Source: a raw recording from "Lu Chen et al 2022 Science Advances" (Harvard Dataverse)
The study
Six head-fixed mice were filmed with a miniscope and a behaviour camera during air, heat or von Frey filament stimuli to the face, with whiskers intact or trimmed off. The authors' code scores stimuli, whisking and wiping.

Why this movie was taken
It is one heat session, whiskers intact, from that set; the excerpt was not chosen for its content. An awake C57 mouse on a wheel has synapsin-GCaMP6f (brighter when calcium rises) in layer 2/3 of barrel cortex, around the C2 barrel. Large left panel: smoothed local dF/F, broad background changes subtracted; black is each pixel's 30th percentile, white +7.9%. Vessel outlines there can come from motion or blood volume. Top right: raw fluorescence, same field, half size. Bottom right: camera view, log contrast, nearly dark with the lamp off; whisk cycles are not resolved. A halogen lamp heats the whisker pad; it is on in frames 21-45 (121.6-126.5 s) and 123-148 (142.2-147.1 s). There are 160 frames of 0.2 s (mean of 4 at 20 Hz), covering 117.6-149.6 s of a 38-min recording. Brain panels are rigidly motion-corrected. Camera sync is approximate, so sub-second lags are unreliable. Pixel size unknown.

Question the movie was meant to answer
Does calcium in barrel cortex, or the mouse's visible behaviour, change around noxious heat to the whisker pad, and if so where and when?

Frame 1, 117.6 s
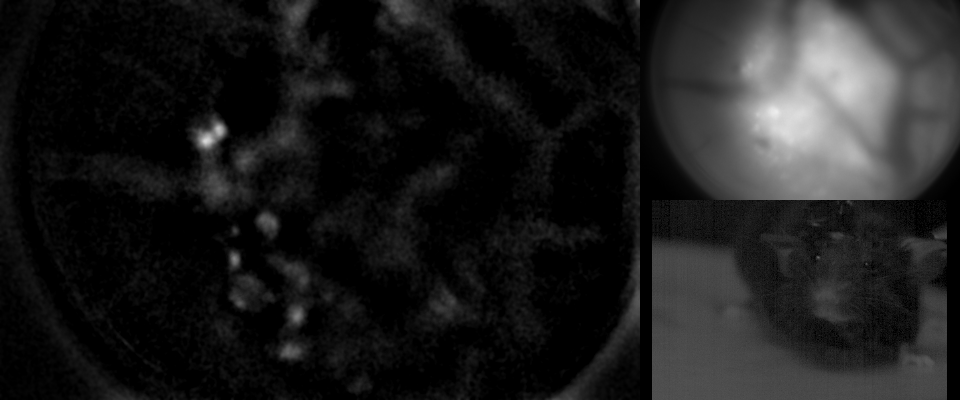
Layer 2/3 of this mouse's barrel cortex receives facial input through a relay: trigeminal afferents in the whisker pad excite brainstem neurons, which drive the thalamus and then cortex, mainly through layer 4. Whisker follicle mechanoreceptors dominate the well-mapped barrel route. Noxious heat instead recruits thin-fibre nociceptors, many carrying TRPV1 in other work, whose signals reach cortex by less sharply mapped paths. Layer 2/3 pyramidal cells normally fire sparsely, and GCaMP6f reports their spikes as calcium rises that outlast the spikes by several hundred milliseconds. The lamp will test whether heat recruits these neurons, and whether the animal whisks, moves or wipes its face. Because movement itself drives barrel cortex, the two must be separated.

Now, 4 s before the lamp, the cortex shows sparse ongoing activity: a tight pair of spots, probably neighbouring somata, is well above its low baseline, and a loose string of weaker spots is active nearby, while most of the field is quiet. The faint branching bands follow vessels in the raw image, so they probably reflect blood volume or motion rather than spikes. The mouse faces the camera with its whiskers spread and one forepaw low beside the body, not at the face, so no wipe is under way.

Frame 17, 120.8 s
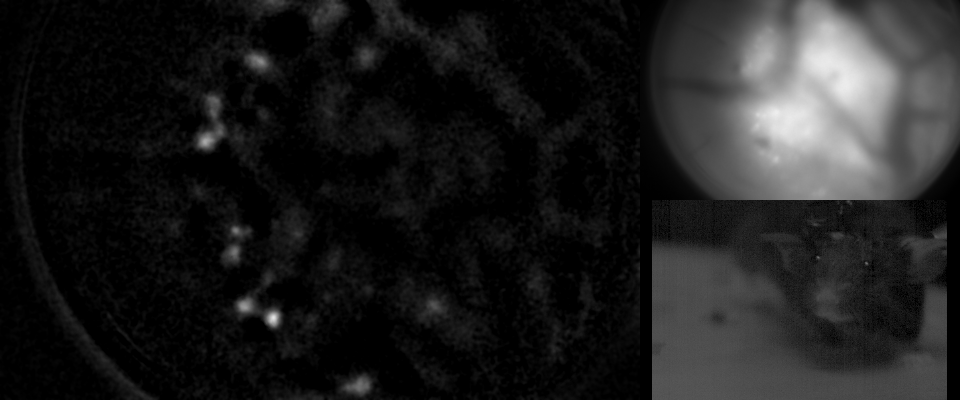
Different layer 2/3 neurons take turns being active without any heat, and partway through the interval the mouse starts to move. While it is still sitting quietly, one member of the bright pair climbs to a peak near 118.6 s and then declines. A compact spot in the string below flares by 118.2 s and fades over the next second or two, and a new spot rises on the other side of the pair by 119.2 s. These staggered rises, each fading slowly, fit separate spike bursts in individual cells, stretched by slow calcium and indicator decay. They also add up to a modest general rise from 118.2 to 119.2 s, so a shared change of state before movement could contribute.

At 119.4 s the trunk shifts and blurs, and marks then sweep across the wheel surface, so the mouse is probably running. A paw-like shape appears briefly beside the left cheek at 120.0 s, and at 120.2 s digits show just below the snout with a paw on the wheel; none overlaps the snout, so this is probably a high step or a brief stroke. Two neighbouring spots are bright by 120.8 s, but most of the field stays quiet. Movement therefore precedes the lamp, so later activity cannot be credited to heat alone. The vessel bands also change around movement onset, probably through brain motion or blood volume.

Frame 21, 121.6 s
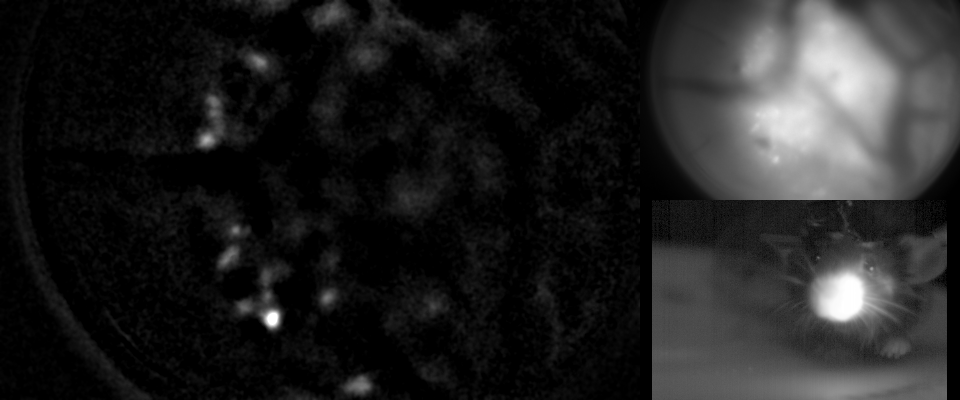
Radiant heat now begins reaching the whisker pad of a mouse that is already moving, and barrel cortex shows no abrupt, field-wide response. The snout is faintly lit at 121.2 s, bright at 121.4 s and saturated by 121.6 s. Skin warms more slowly than the lamp brightens, so few nociceptors have probably reached threshold yet; in other work TRPV1 opens near 43 °C.

One neuron of the lower bright pair keeps climbing while its neighbour fades. Its rise began in the dark, so heat did not start it. A separate spot nearby emerges by 121.2 s and is clearer at 121.6 s, too early and too isolated to assign to heat. Stepping or whisker contact could drive these cells, as could ongoing activity. The darkening along a vessel probably reflects blood volume or motion.

The forepaw changes position but ends low, below the spread whiskers, consistent with stepping rather than wiping.

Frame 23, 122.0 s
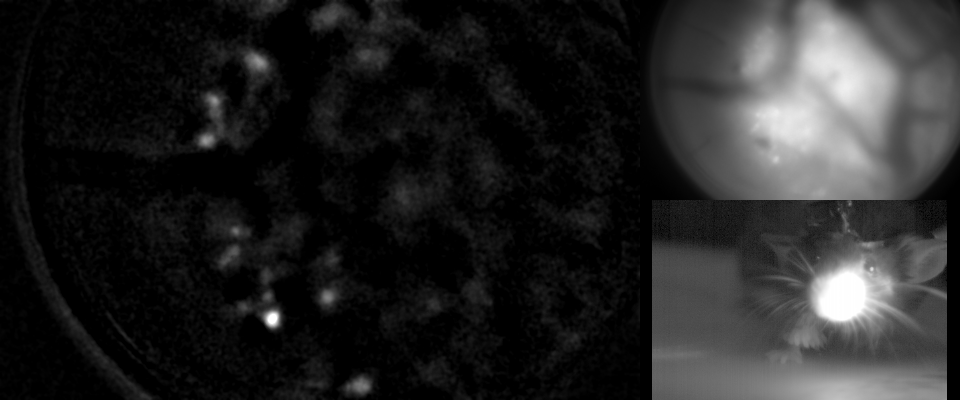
Barrel cortex still shows no recruitment that can be tied to heat 0.4 s into the lamp. The same few layer 2/3 neurons dominate: the lower bright cell stays high, its small neighbours fade, and the uppermost spot near the string strengthens modestly by 122.0 s. That spot was already active before the lamp, so its rise fits continuing spikes in an individual cell. Bands beside vessels and the window rim brighten at 121.8 s and fall back by 122.0 s, too briefly and too closely matched to edges for GCaMP6f decay; brain movement explains them better.

The forepaws swap position quickly. One is low on the mouse's left at 121.6 s, both are visible at 121.8 s, and by 122.0 s paw shapes lie below the right side of the snout. This fits alternating steps, although the upper paw is close enough to the lit face that the start of a reach cannot be excluded. The whiskers fan widely on both sides, possibly protracted for whisking, but brighter light also reveals more of them.

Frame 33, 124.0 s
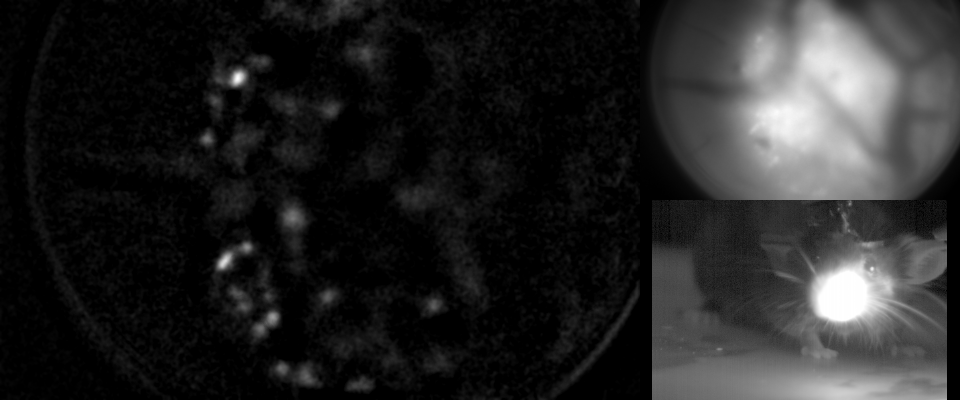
Roughly 1.5 to 2.4 s into heating, a different small set of layer 2/3 neurons becomes active, while most of the field stays quiet. A broad spot between the two clusters climbs steadily from about 122.4 s and holds to 124.0 s, probably one defocused cell or several close together. Near the upper string, one compact spot appears by 123.4 s and intensifies through 124.0 s, as the long-active lower bright cell fades.

This timing would suit skin warming to nociceptor threshold, but the mouse is still moving, so heat, stepping and whisker input remain confounded. The partial ring of spots in the lower cluster is less secure: it emerges around 123.4 s as the window rim shifts and surrounds a dark patch in the raw image, so brain movement may have exposed or sharpened it.

The forepaws keep changing position near the wheel, and one rests there at 124.0 s. The earlier possible reach therefore looks more like a step; no face wipe is visible.

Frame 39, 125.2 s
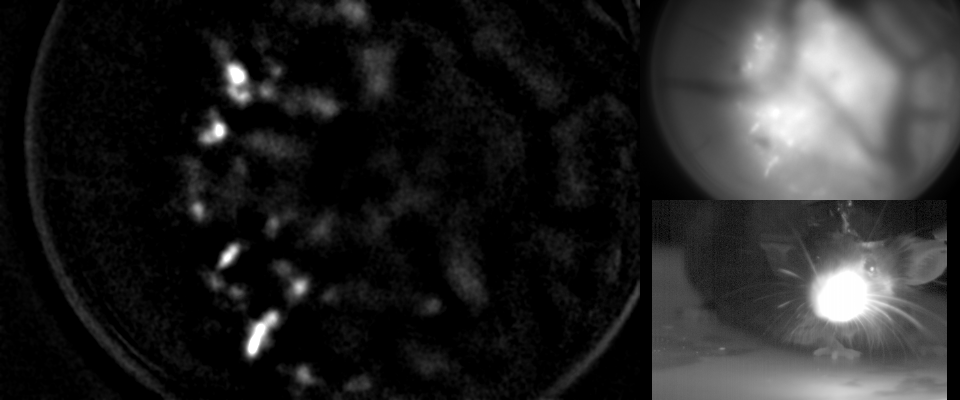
Between about 2.4 and 3.6 s of heating, the mouse comes to a halt and fluorescence rises at many layer 2/3 sites together, although tissue movement may explain much of it. The area of bright signal more than doubles from 124.0 to 124.8 s, as the upper bright spot, a spot lower in the string and the lower cluster all intensify and then stay high. A shared input from heated skin could recruit cells this way, and so could a change of brain state as running stops. However, the strongest new signal is a streak, longer than a compact soma, and it and the upper cluster also sharpen in the raw image as vessel bands emerge across the field and the window rim brightens. A brain shift in depth, which rigid correction cannot remove, probably brought bright processes or other structures into focus; calcium may add to this. This strengthens the doubt about the earlier ring. The broad spot between the clusters fades, by calcium decay or defocus.

One forepaw is planted under the snout with its digits spread from 124.4 s, and the trunk and wheel marks hold still, so stepping has paused. The whiskers also look sharper, so they are probably held fairly still. The posture change could shift the brain. No paw wipes the face.

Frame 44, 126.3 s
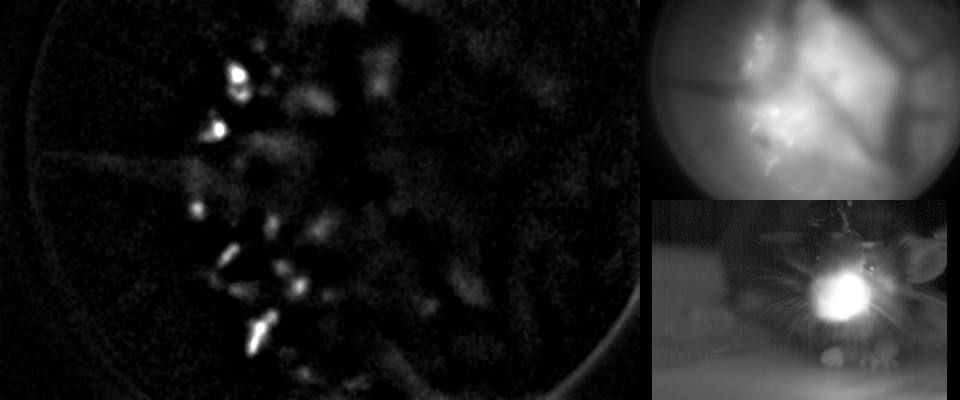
About 4 s into heating, the mouse lifts its forepaws to the heated side of its face, the first likely wipe here. Two lit, rounded paw shapes appear beside the lower snout at 125.7 s, next to the whisker pad on the mouse's left. One remains against the snout at 125.9 s while another paw is below it. By 126.1 s the paws are sweeping down under the chin, and both are low again at 126.3 s. Skin heated enough to drive nociceptors could trigger this through brainstem circuits without needing cortex. Grooming could look similar, and glare hides actual contact.

The joint rise in layer 2/3 reaches its maximum as the paws arrive and then declines. Several compact sources in and between the clusters, which began climbing at about 124.2-125.0 s, peak at 125.4-125.7 s. They started before any visible contact, so touch did not launch them, although movement preparation, heated skin or the earlier halt might have. No strong source begins with the stroke, although paws disturbing whiskers should excite mechanoreceptors. The upper spots and lower streak stay bright, the streak dimming slightly, as the window rim abruptly fades and a vessel band emerges by 126.3 s, so lateral shift alone is unlikely to explain them; a lasting focus change or sustained calcium remains possible.

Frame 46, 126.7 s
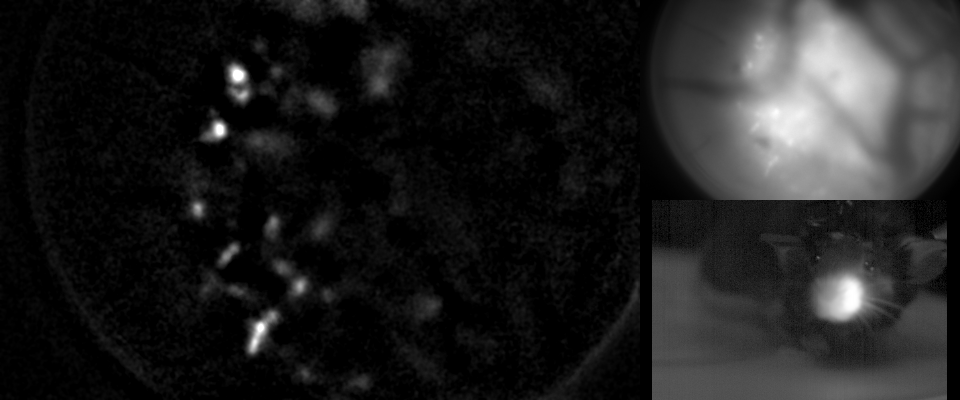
Heating ends, but the barrel cortex signal does not switch off with the lamp. The snout dims by 126.5 s and further by 126.7 s, while its skin should cool more slowly, so nociceptors may outlast the light. The upper layer 2/3 spots hold nearly steady, and the lower streak and broad patches weaken only slightly. GCaMP6f decay would carry signal across this short interval even if spiking had stopped, so continued firing cannot be inferred. No new site lights up as an offset response.

The vessel band and the bright window rim fade while the compact spots remain, showing again that those bands vary independently of the spots. The streak is still sharp in the raw image, so a lasting focus change remains possible.

The forepaws separate: one moves sideways at wheel level as the other disappears from view, and the trunk's outline shifts. The mouse has probably resumed stepping, with no second wipe visible. Whiskers vanish mainly because the light is failing, so their loss does not show retraction.

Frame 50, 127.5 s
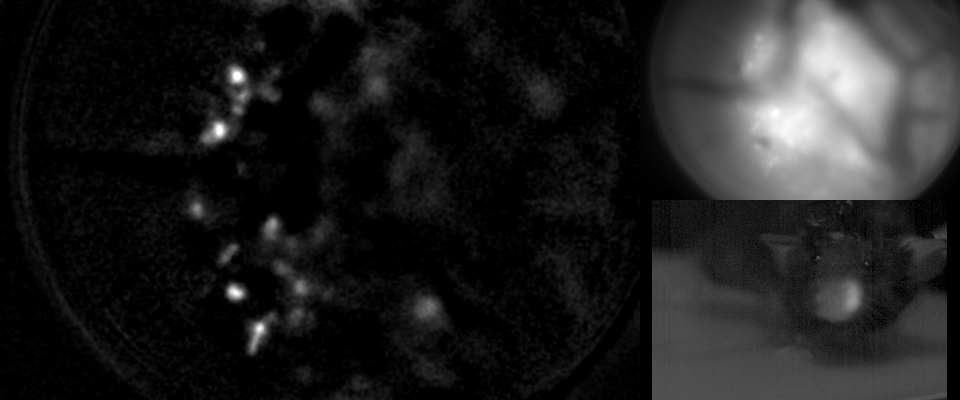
About a second after heating ends, two layer 2/3 sites gain fluorescence while earlier signals decline. A compact spot in the lower cluster is weak at 126.9 s, distinct by 127.1 s and bright by 127.5 s. An isolated spot toward the middle of the field rises more gradually. The climb over several samples suits calcium building up during repeated spikes, possibly from cooling skin, stepping or ongoing activity. However, the lower spot borders the dark patch in the raw image, and vessel bands and the window rim shift from 127.1 s, so movement could contribute. The isolated spot is a somewhat safer candidate for neural activity.

The streak weakens and looks less sharp in the raw image, consistent with focus drifting back, calcium decay or both. The upper spots persist.

The trunk outline keeps changing and a paw appears low at wheel level at 126.9 and 127.5 s, supporting stepping. No second wipe is visible; the wheel and movement, rather than heat alone, remain plausible drivers.

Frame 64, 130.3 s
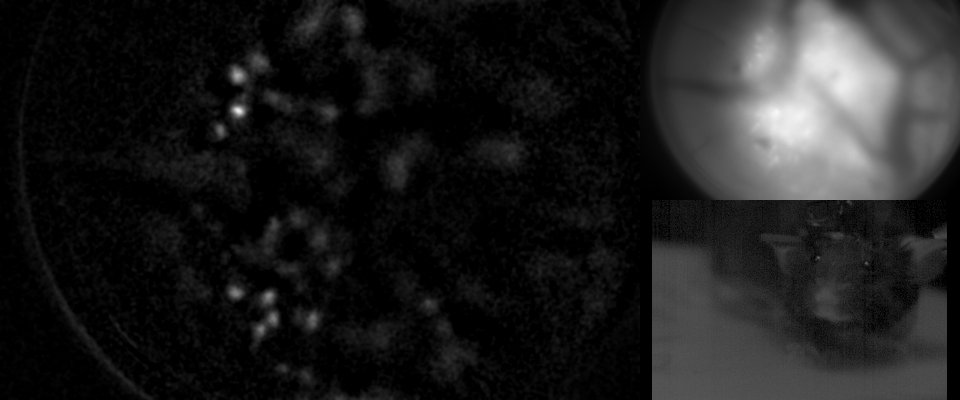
Over the 1-4 s after the lamp, the active set of layer 2/3 neurons turns over and its overall signal falls, while the mouse probably keeps running. The isolated site strengthens to 127.9 s, is joined by an adjoining spot by 128.5 s, and both fade almost to background by 130.3 s. This staggered, seconds-long rise and fall supports the earlier reading of calcium transients, probably in neighbouring cells. In the upper string, the lower spot declines as one between it and the top becomes the brightest by 128.5 s and persists, while a pair beside the streak also emerges. The spot near the dark patch and the streak weaken, through calcium decay, focus drift or both. A faint ring of small spots forms between the clusters, but it lies next to the dark patch instead of around it, so it is not the earlier ring returning; several weakly active cells or a vessel outline could produce it.

The trunk swings, a wheel mark passes and low paws appear near the wheel, without a visible wipe. The lamp's afterglow still fades on the snout, so heating probably tapered off. Cooling skin, running and ongoing activity could all drive these cells.

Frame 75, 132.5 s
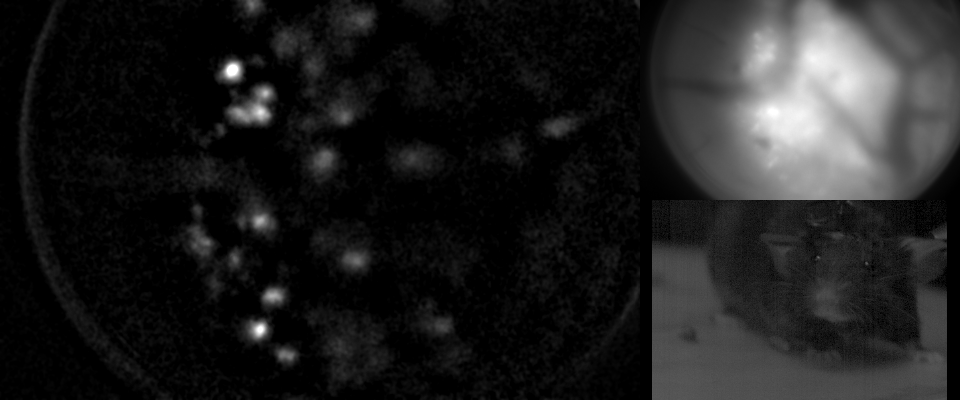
Layer 2/3 activity rises across both clusters and the area between them around the time the mouse stops running, 4-6 s after the lamp went off. Two broad spots between the clusters begin to rise at about 130.6 s, while the trunk is still swinging. By 131.1 s the trunk is sharp, the wheel mark stays put and the forepaws rest low. The whiskers then resolve in near darkness, suggesting they are held fairly still, and no wipe occurs. More sites follow, so the area of bright signal grows almost sixfold from 131.1 to 132.5 s, and the uppermost cell reaches the top of the scale.

The brain probably shifted with the posture change: the window rim brightens from 131.3 s, two upper spots flare for only about half a second, and an arc of spots beside the dark patch is suspect. But several compact spots keep climbing after 131.7 s, with the rim and body nearly steady, which favours calcium buildup. The halt during the first heating brought a similar joint rise, so stopping, through brain state or brain shift, could explain both without heat, although a slow after-effect of heating remains possible here. Other work finds that running usually raises layer 2/3 activity [PMC6565743], so a rise at rest is not simply a running signal.

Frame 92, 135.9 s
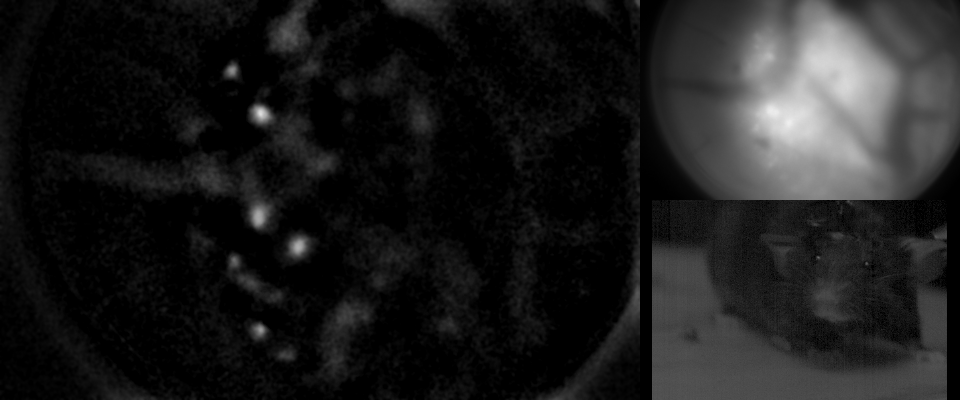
The broad layer 2/3 activity that followed stopping subsides over 1-3 s, and individual neurons again take turns while the mouse sits. The uppermost cell and its neighbours fade gradually, as does the broad spot between the clusters. Against this decline, a compact lower-cluster spot flares by 133.1 s, one cell just below the uppermost jumps between 134.1 and 134.7 s, and another between the clusters climbs from 134.7 s onward. Neighbours moving in opposite directions argue against a common focus shift and favour separate spike bursts.

With the trunk steady and the lamp off for up to 9 s, neither running nor direct heating is needed for these bursts; ongoing activity is the simplest explanation. The forepaws stay low, without a wipe. The whiskers are less distinct by 135.9 s, so slight whisking may contribute. A vessel band strengthens by 133.7 s and persists as the window rim fades, probably reflecting slow blood-volume change or drift rather than spiking.

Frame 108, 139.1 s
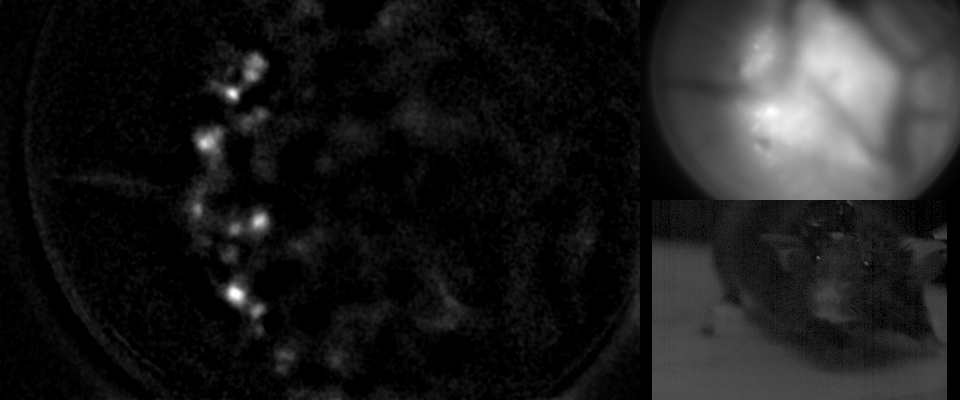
Individual layer 2/3 neurons keep taking turns while the mouse sits, until it shifts posture and many sites light up together about 12 s after the lamp went off. Beside the upper string, a diffuse patch grows by 136.9 s and a bright, compact source stands out there by 137.5 s, while the trunk is still steady. It is the same member of the bright pair that peaked near 118.6 s, again without heat. Its neighbours fade or hold, so a spike burst in one cell or a tight group, without running or heat, is the likeliest cause.

Between 137.5 and 138.3 s the mouse moves a limb and its trunk and wheel mark shift slightly, then it holds still to 139.1 s, with no running or wipe yet. The area of bright signal doubles between 138.3 and 139.1 s, with spots standing out along both clusters. A small posture change or preparation to move could recruit them, but the window rim shifts, the wide vessel band narrows and the upper cluster sharpens in the raw image, so a focus change probably contributes. The brightest lower spot borders the dark patch and is especially doubtful.

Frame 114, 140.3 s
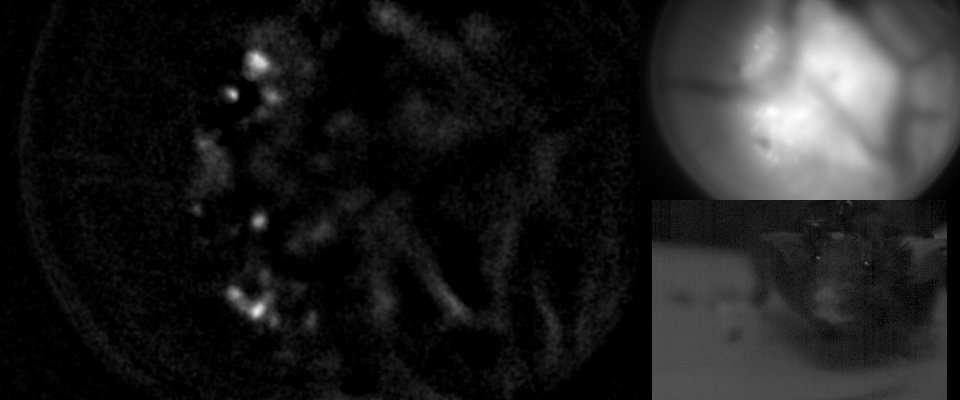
Barrel cortex redistributes its activity rather than rising as a whole as the mouse sets off running at about 139.3 s, still about 3 s before the second heating. In the lower cluster the brightest spot fades from 139.5 s, while its immediate neighbour brightens from 139.9 s and overtakes it by 140.1 s. Both stay visible as separate sources, so a handover between two neurons fits better than one cell sliding sideways, though the nearby dark patch keeps this uncertain. The uppermost cell also strengthens and a spot below it emerges by 139.9 s, as several sites between the clusters weaken, one compact spot there staying fairly bright.

Brain movement clearly contributes: the window rim shifts from 139.5 s, vessel bands appear across the far side, and a compact source in the string blurs into a diffuse patch, suggesting defocus. That deepens doubt about the joint rise at 139.1 s.

The trunk swings and the wheel marks move or blur, with no visible wipe. Running or ongoing activity, not direct heat, could drive these changes. As before the first heating, movement precedes the lamp and will confound the next test.

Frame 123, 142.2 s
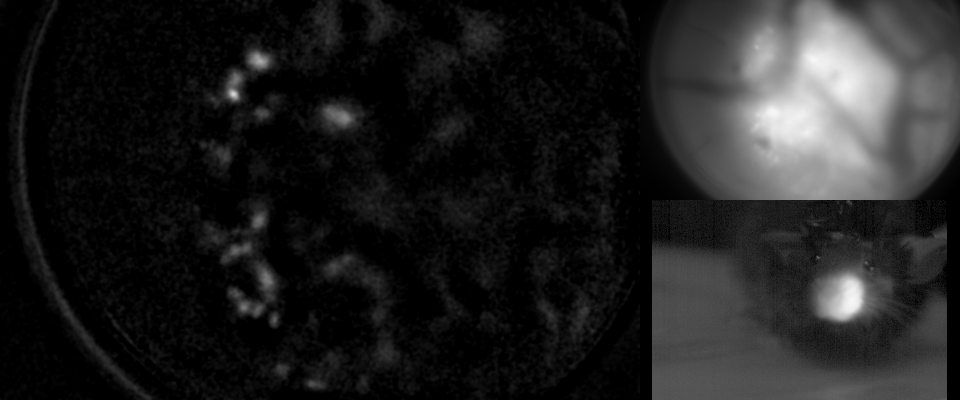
Barrel cortex again changes its active set before heat arrives, so the second lamp onset finds layer 2/3 already active in a mouse that is probably still running. A broad source toward the middle of the field, apart from both clusters, builds from about 141.3 s and is bright by 142.2 s. It keeps climbing while the window rim brightens and dims from sample to sample, which favours calcium buildup in one defocused cell or a tight group over brain movement. Meanwhile the uppermost cell declines and one just below it peaks near 141.5 s.

In the lower cluster, the brightest spots fade and a partial ring around the dark patch appears by 141.5 s, in the dark. It shares only some spots with the ring of the first heating, so it is not an exact repeat, but it shows that heat is not needed for bright spots to outline this patch.

The trunk keeps swinging. At 141.1 s a paw-like shape lies beside the left cheek with another paw below the chin, neither overlapping the snout; this brief lift, in the dark, could be a high step or a short stroke. The snout first glows faintly at 142.0 s, too late for heated skin to explain these rises; running, whisker input or ongoing activity could.

